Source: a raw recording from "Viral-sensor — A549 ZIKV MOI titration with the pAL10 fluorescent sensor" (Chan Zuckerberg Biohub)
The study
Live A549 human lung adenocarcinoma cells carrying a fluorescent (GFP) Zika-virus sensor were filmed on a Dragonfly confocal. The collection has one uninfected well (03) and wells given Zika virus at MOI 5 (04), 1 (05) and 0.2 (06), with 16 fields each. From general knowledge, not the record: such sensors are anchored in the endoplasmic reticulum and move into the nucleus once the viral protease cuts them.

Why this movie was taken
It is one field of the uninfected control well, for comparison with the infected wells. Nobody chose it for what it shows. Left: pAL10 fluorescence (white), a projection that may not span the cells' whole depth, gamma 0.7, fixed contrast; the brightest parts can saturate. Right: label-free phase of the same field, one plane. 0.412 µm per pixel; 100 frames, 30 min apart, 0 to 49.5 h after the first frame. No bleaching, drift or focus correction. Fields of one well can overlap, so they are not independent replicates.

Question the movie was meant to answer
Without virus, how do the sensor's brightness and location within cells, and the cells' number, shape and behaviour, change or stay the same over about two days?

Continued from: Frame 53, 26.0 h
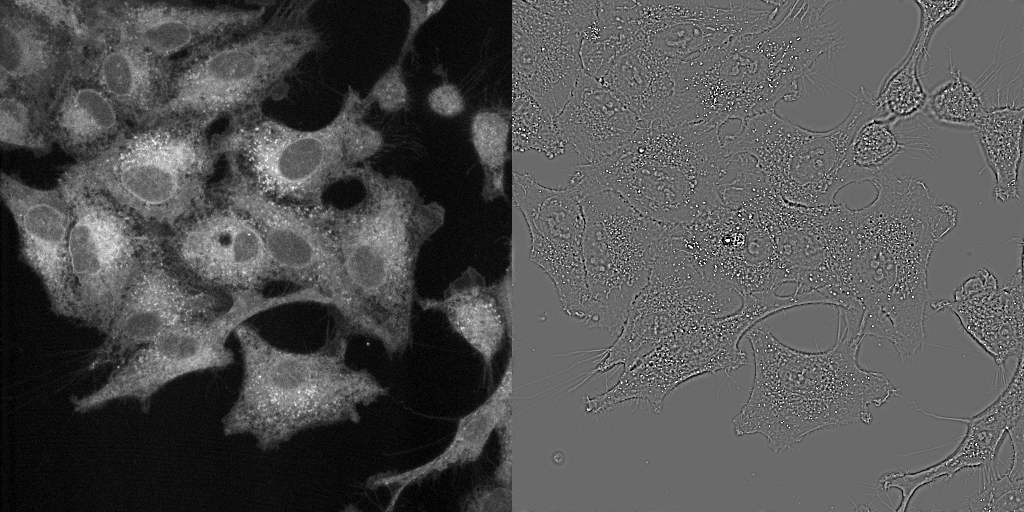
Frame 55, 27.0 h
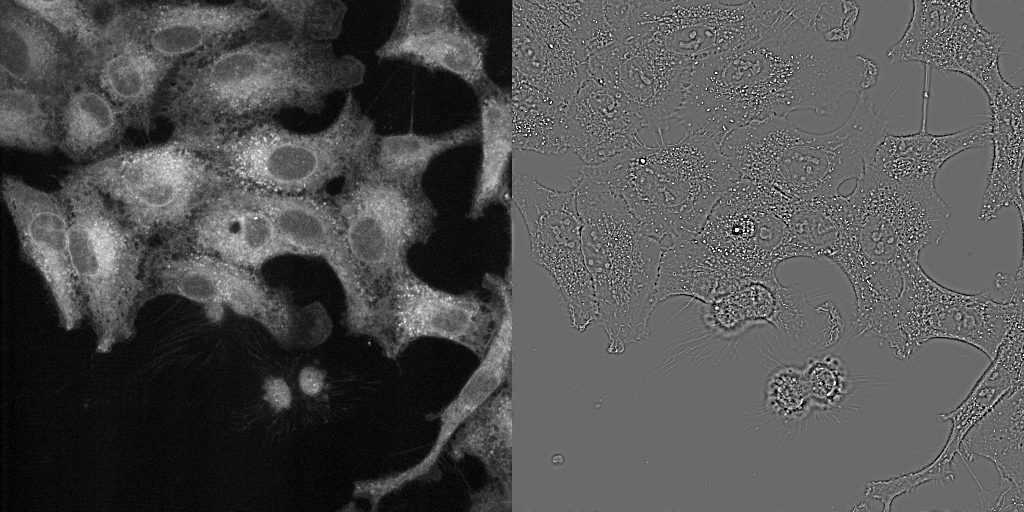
Two neighbours along the lower margin round up almost together, one clearly dividing and the other probably doing so. The spotted cell below the arch is still flat at 26.0 h. By 26.5 h it has contracted, keeping one narrow tail among retraction fibres, and by 27.0 h two small, touching bodies remain, so rounding and division take an hour or less. The spindle cell's arch breaks by 26.5 h, and its body narrows and pulls back. At 27.0 h its old track is a fan of fibres, and two adjoining round bodies appear in phase but scarcely in pAL10, probably because they sit above the imaged depth. The cell that entered from the left pushes a thin, ER-poor lamella into the vacated space.

At the upper right, two small bodies respread, one joining the cluster. A straight thread with a central bead links it to the cell above, perhaps a midbody bridge between sisters. The spotted right-edge cell now joins the island broadly. Flat cells keep dim, rimmed nuclei.

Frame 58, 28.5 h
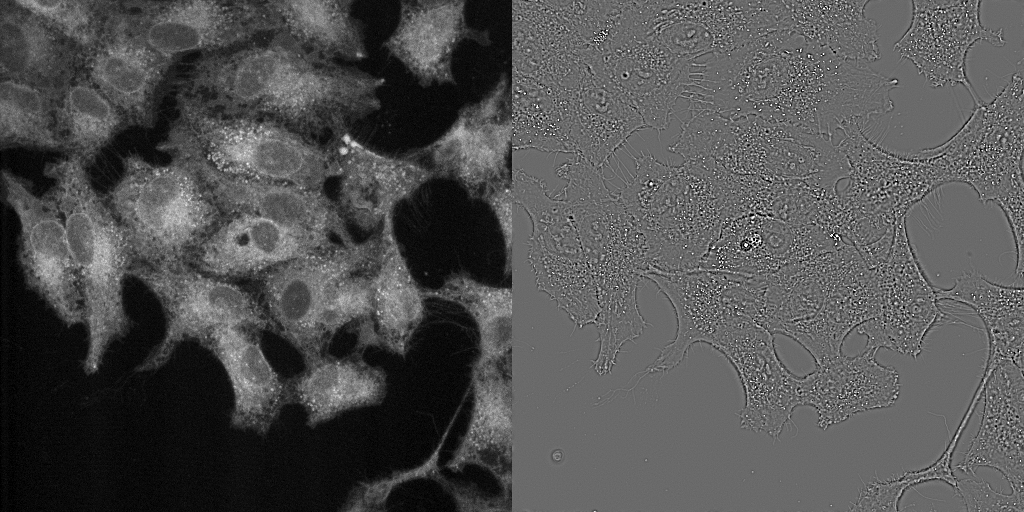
The daughters below the cluster respread within half an hour and use their new contacts to rejoin the island. Two compact bodies at 27.0 h become angular cells by 27.5 h, each reaching an arm toward a different neighbour. Their arms broaden by 28.5 h, enclosing small gaps, and the left daughter shows a rimmed nucleus. The rounding along the spindle cell's track was probably also mitosis: one body flattens into an elongated cell with a visible nucleus by 28.0 h, but its sister cannot be followed. The beaded thread between the upper right cells is gone by 27.5 h, compatible with abscission or simple breakage.

New gaps crossed by fibres open between the upper sheet and the cluster, so divisions add cells without sealing it.

One right-central cell changes abruptly: its rimmed nucleus gives way to patchy pAL10 with bright marginal blobs at 28.5 h. A neighbour sliding over it, early mitosis or damage could explain this. Other visible nuclei stay dim.

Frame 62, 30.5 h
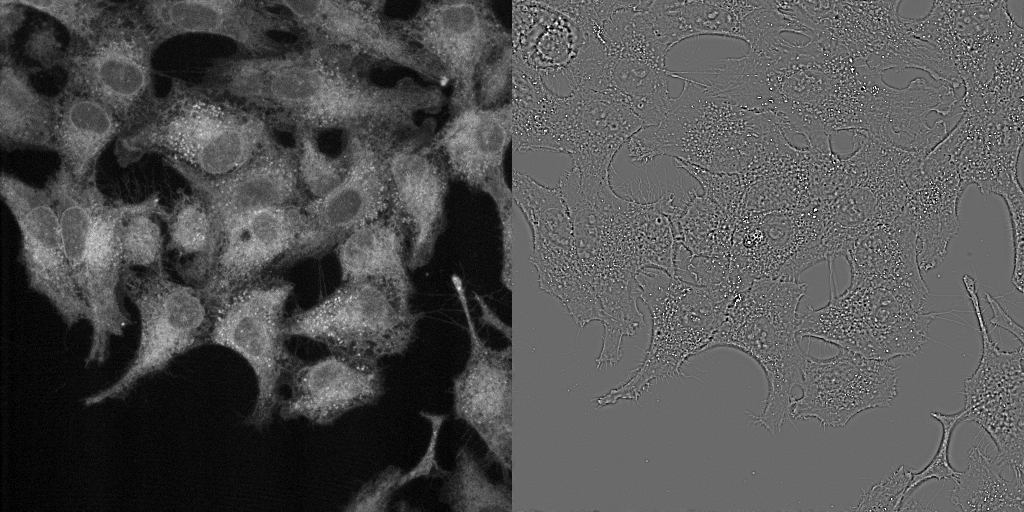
Two more cells divide, and pAL10 shows the disassembly and return of the nuclear envelope. A cell left of the vacuole-bearing cell is flat with a rimmed nucleus at 29.5 h, a sphere at 30.0 h with bright pAL10 patches around a dark, irregular centre, and two small bodies at 30.5 h. Its retreat leaves a fibre-crossed gap below the upper sheet. The right-central cell that became patchy at 28.5 h was probably in mitosis too: two small bodies separate there by 29.0 h and show nuclear outlines by 29.5 h, weakening the damage explanation. A third cell, in the upper left, rounds by 30.0 h without yet splitting.

Meanwhile the cell with the darkest nucleus crawls past the vacuole-bearing cell toward those daughters. A new gap opens behind it, bridged by straight strands, while the lower cells keep a concave edge consistent with tension. The right-hand neighbour's broad contact breaks by 29.5 h, leaving fine fibres. Even this migrating nucleus stays dark and rimmed, so neither division nor movement causes sustained nuclear accumulation.

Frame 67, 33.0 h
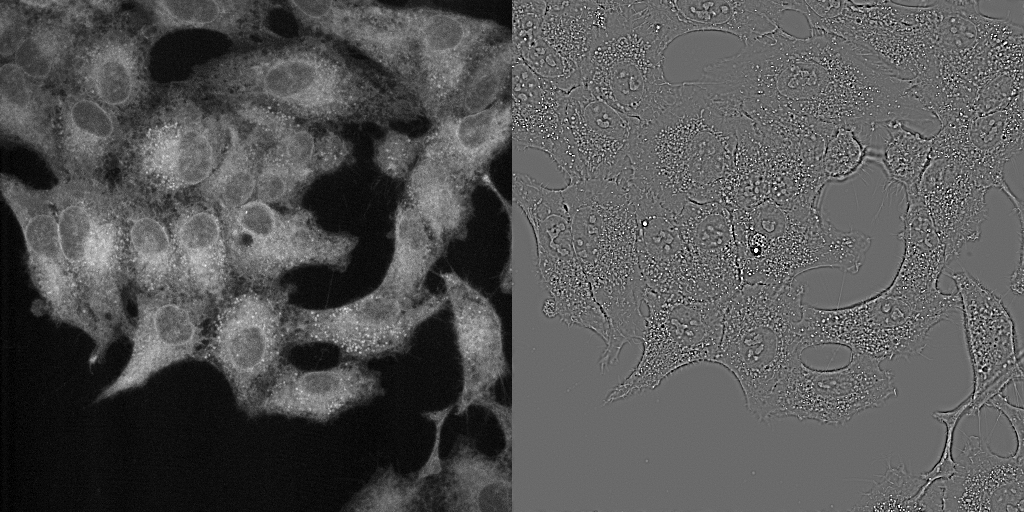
Two more cells divide within the cluster, and pAL10 returns to its interphase pattern after the first. The cell above the vacuole-bearing cell is flat at 30.5 h; by 31.0 h patchy pAL10 surrounds a dark, irregular centre. Two daughters flank a new gap at 31.5 h, show nuclear outlines by 32.0 h and help close the gap by 32.5 h. The migrating dark-nucleus cell, still flat at 32.0 h, rounds with a similar dark centre at 32.5 h. By 33.0 h its daughters stand apart, linked by a phase-bright bridge, probably the cytokinetic midbody bridge. Its withdrawal and rounding enlarge the gap into which the vacuole-bearing cell protrudes, while the right-hand cells hold a smooth concave edge suggesting tension.

The earlier left-hand daughters lengthen side by side with rimmed nuclei, helping seal the gap below the upper sheet. The rounded upper-left cell flattens by 31.0 h, but its daughters cannot be assigned. The lower right cell links to the right-edge cell from 31.5 h. Nuclear accumulation remains absent.

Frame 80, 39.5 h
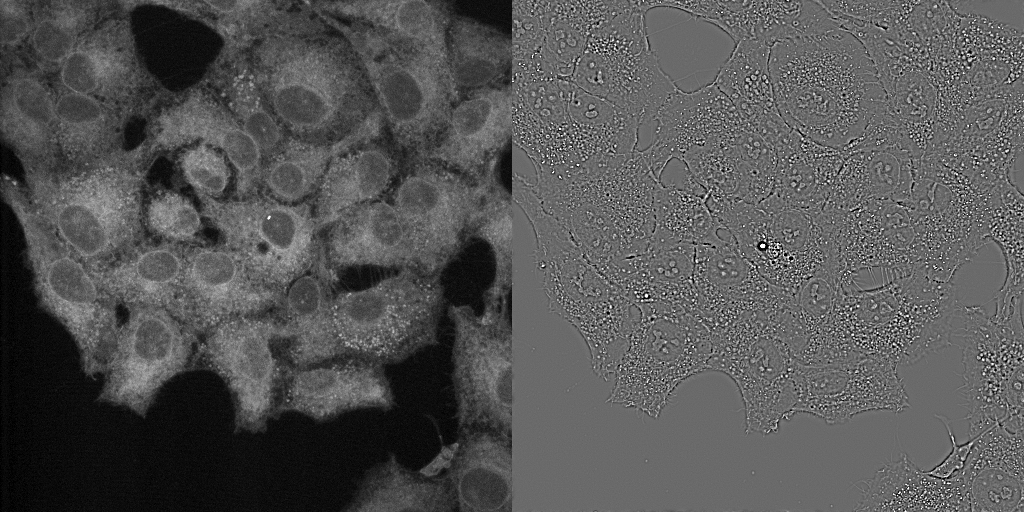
The cells now seal most of the island's inner gaps by combining spreading with invasion. By 34.0 h the daughters of the dark-nucleus cell have rimmed nuclei, and they close the upper part of the gap together with the vacuole-bearing cell. A small cell beside the latter, probably one of those daughters, then crawls into the remaining holes: its thin, faint lamella enters by 36.0–37.5 h, its body follows at 38.5 h, and both holes are filled by 39.5 h. Closure therefore needs migration as well as added cells. A new slit, crossed by parallel fibres, opens above the spotted cell as its neighbours separate, while the upper-left hole enlarges.

The broad cell with one-sided dense ER rounds by 38.5 h, with patchy pAL10 around a dark, ring-like centre, probably a mitotic chromosome array excluding ER. Two compact daughters lie there by 39.0 h, and both show nuclear outlines again at 39.5 h.

The vacuole-bearing cell shows a bright spot at its nuclear edge again. Such a spot has come and gone near this nucleus since the first hours, perhaps an aggregate drifting through the imaged depth; its nucleus stays dark, arguing against reporter release.

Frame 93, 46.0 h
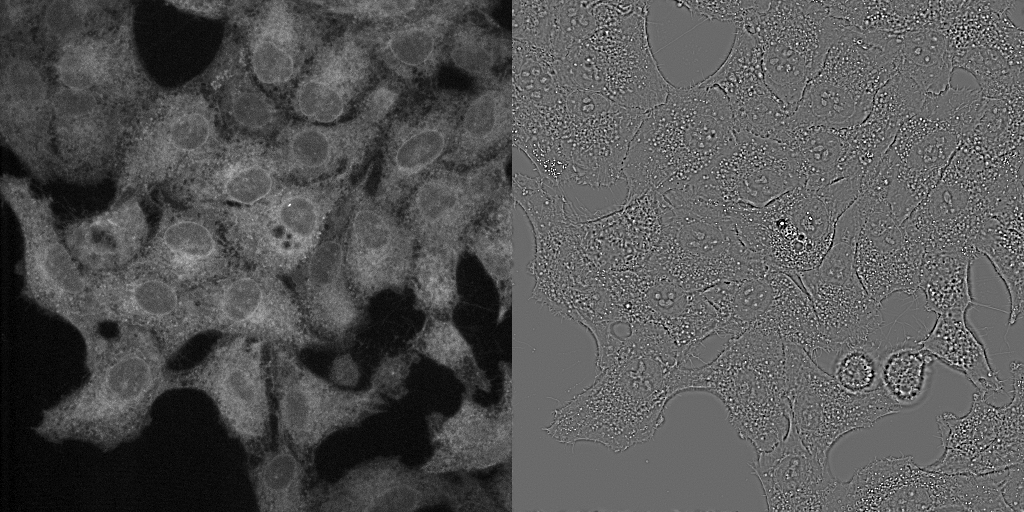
A run of divisions pulls the nearly sealed island open again, because each rounding cell gives up its flat contacts faster than its daughters can restore them. The large upper cell rounds by 40.5 h, with patchy pAL10 around a dark ring-like centre and fibres across the space it vacates; two cells with visible nuclei occupy its site by 41.5 h. Its right neighbour follows: it contracts with bright clumps around a dark centre at 41.0 h, is two bodies joined by a bridge at 41.5 h, and flat cells with rimmed nuclei fill that area by 43.0 h. A cell at the right edge is a sphere at 44.0 h, and two bodies lie there at 44.5 h. At the lower right, one cell is a sphere at 45.0 h, two touching small bodies at 45.5 h and two joined, spreading cells at 46.0 h. The spotted cell rounds to a phase-dense sphere at 45.5 h and is two by 46.0 h, faint in pAL10 probably because they sit above the imaged depth; one sphere becoming two fits division better than death. A left-hand cell is in mitosis by 46.0 h, its pAL10 ringing a dark centre.

Meanwhile, a small dim cell squeezes between the lower cells and crawls outward. Interphase nuclei keep their rims, without sustained reporter accumulation.

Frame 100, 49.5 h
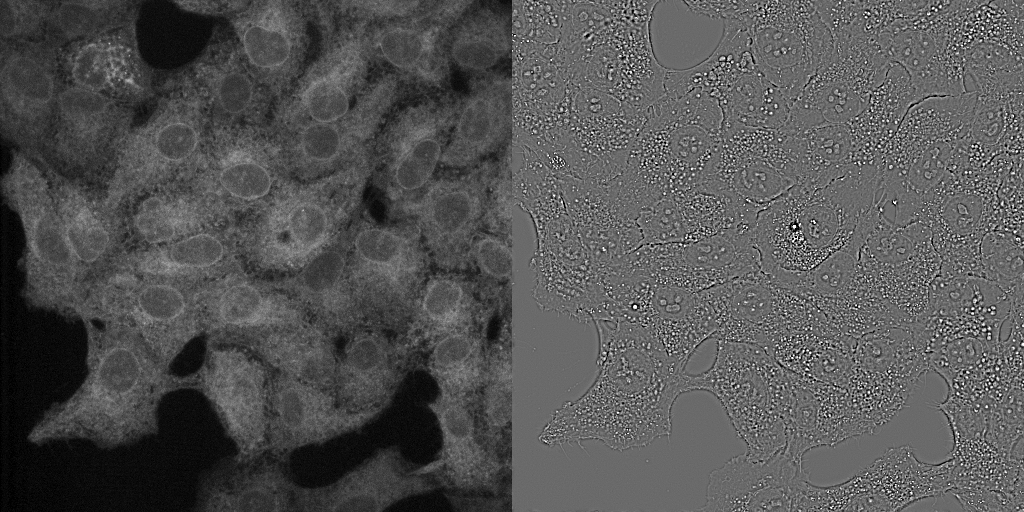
The daughters of the recent divisions respread and reseal much of the island, so the reopening was temporary. The two spheres at the lower right flatten by 46.5 h, spread against each other by 47.0 h and fill most of the hole by 48.0 h, when one nucleus is clearly rimmed. This confirms that they were daughters, not dying cells. The left-hand mitotic cell gives way to small bodies by 46.5 h, and flat cells with rimmed nuclei then occupy the area and close the adjoining gap. The joined lower-right pair also regains clear nuclear rims.

In an upper-left cell, pAL10 gathers abruptly between 47.0 and 47.5 h into a bright, coarse perinuclear network that persists to the end. Its nucleus keeps a rim and stays dimmer than the clumps, so reorganised ER, aggregates or lysosomal material fits better than cleavage. The vacuole-bearing cell's several voids dwindle to one main void, through shrinkage, fusion or a shift in depth.

After two days of crowding, migration and repeated mitosis, interphase cells keep the ER meshwork and rimmed nuclei, without sustained nuclear accumulation.

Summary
Uninfected A549 cells carry pAL10 in an ER-like meshwork continuous with the nuclear envelope. They grow from about a dozen cells in a loose island to roughly three times as many in a nearly continuous sheet by 49.5 h, through division and probably some immigration; cell cover rises from about a third of the field to four-fifths.

Until about 20 h, crawling dominates. Cells stretch junctions into threads, break them and form new ones, as when the lower left cell frees itself at 11.0 h and rejoins by 13.5 h. Divisions (daughters at 2.5, 3.5, 5.0, probably 9.5, 21.5 and 24.0 h, then often from 26 h) add cells but also open gaps, because a rounding cell gives up its flat contacts. Spreading and invasion mostly seal the island by 39.5 h; a run of divisions reopens it by 46.0 h, and respreading daughters largely close it by 49.5 h.

In clearly caught mitoses, pAL10 loses its nuclear rim and surrounds a dark centre, probably chromosomes excluding ER; rims usually return within about an hour.

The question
Partly answered. Location is clear: interphase cells keep an ER-like meshwork and rimmed nuclei throughout. At 0.0, 11.0, 22.0, 28.5 and 49.5 h, nuclear signal is level with or somewhat below the nearby cytoplasm (median ratio 0.8–1.1). In one MOI 5 field of this experiment at 29.5 h, bright nuclei reach about 2 to 11 times their cytoplasm; nothing like that is sustained here. Exceptions are brief: mitotic rearrangement (4.5, 21.0, 23.5, 30.0 h) and nuclei probably hidden by overlying ER (13.5 h). Number rises, and shapes change from stretched and motile to flat and crowded.

Mean brightness over cell-covered area falls by about a quarter between the first and last 5 h, while the field's total signal rises about 1.6-fold. Two other control fields fall similarly (26% and 31%), so the trend is not peculiar to this field. Its cause is unresolved: spreading, bleaching, focus drift and lower expression cannot be separated, and consecutive frames can differ by about 10%.

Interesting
1. Small pAL10 spots become conspicuous in many cells from about 14 h, remain common to about 33 h and are much rarer at 49.5 h, except in one cell with perinuclear clumps. A measure of fine bright texture halves over the second day, and it also falls late in two other control fields while nuclear rims stay sharp, so focus alone is a weaker explanation. The spots may reflect ER turnover, aggregation or lysosomal delivery as the culture changes. LysoTracker, LC3 staining and z-stacks would test this.

2. The vacuole-bearing cell keeps a pAL10-poor void throughout and is never seen dividing while neighbours do. Phase granules fill the void all along, so it is a packed inclusion rather than clear fluid. The cell could have paused its cycle, perhaps around an engulfed body, lysosomal mass or lipid cluster. Persistence is fairly certain, arrest only possible. A FUCCI reporter, neutral-lipid dye and LAMP1 staining would help.

3. One daughter carries an intense pAL10 bar just after division at 2.5 and 5.0 h. ER packing against re-forming chromatin could briefly mimic nuclear signal and mislead automated scoring. Confidence is moderate, since later divisions lack a clear bar. A histone marker and five-minute z-stacks would test it.

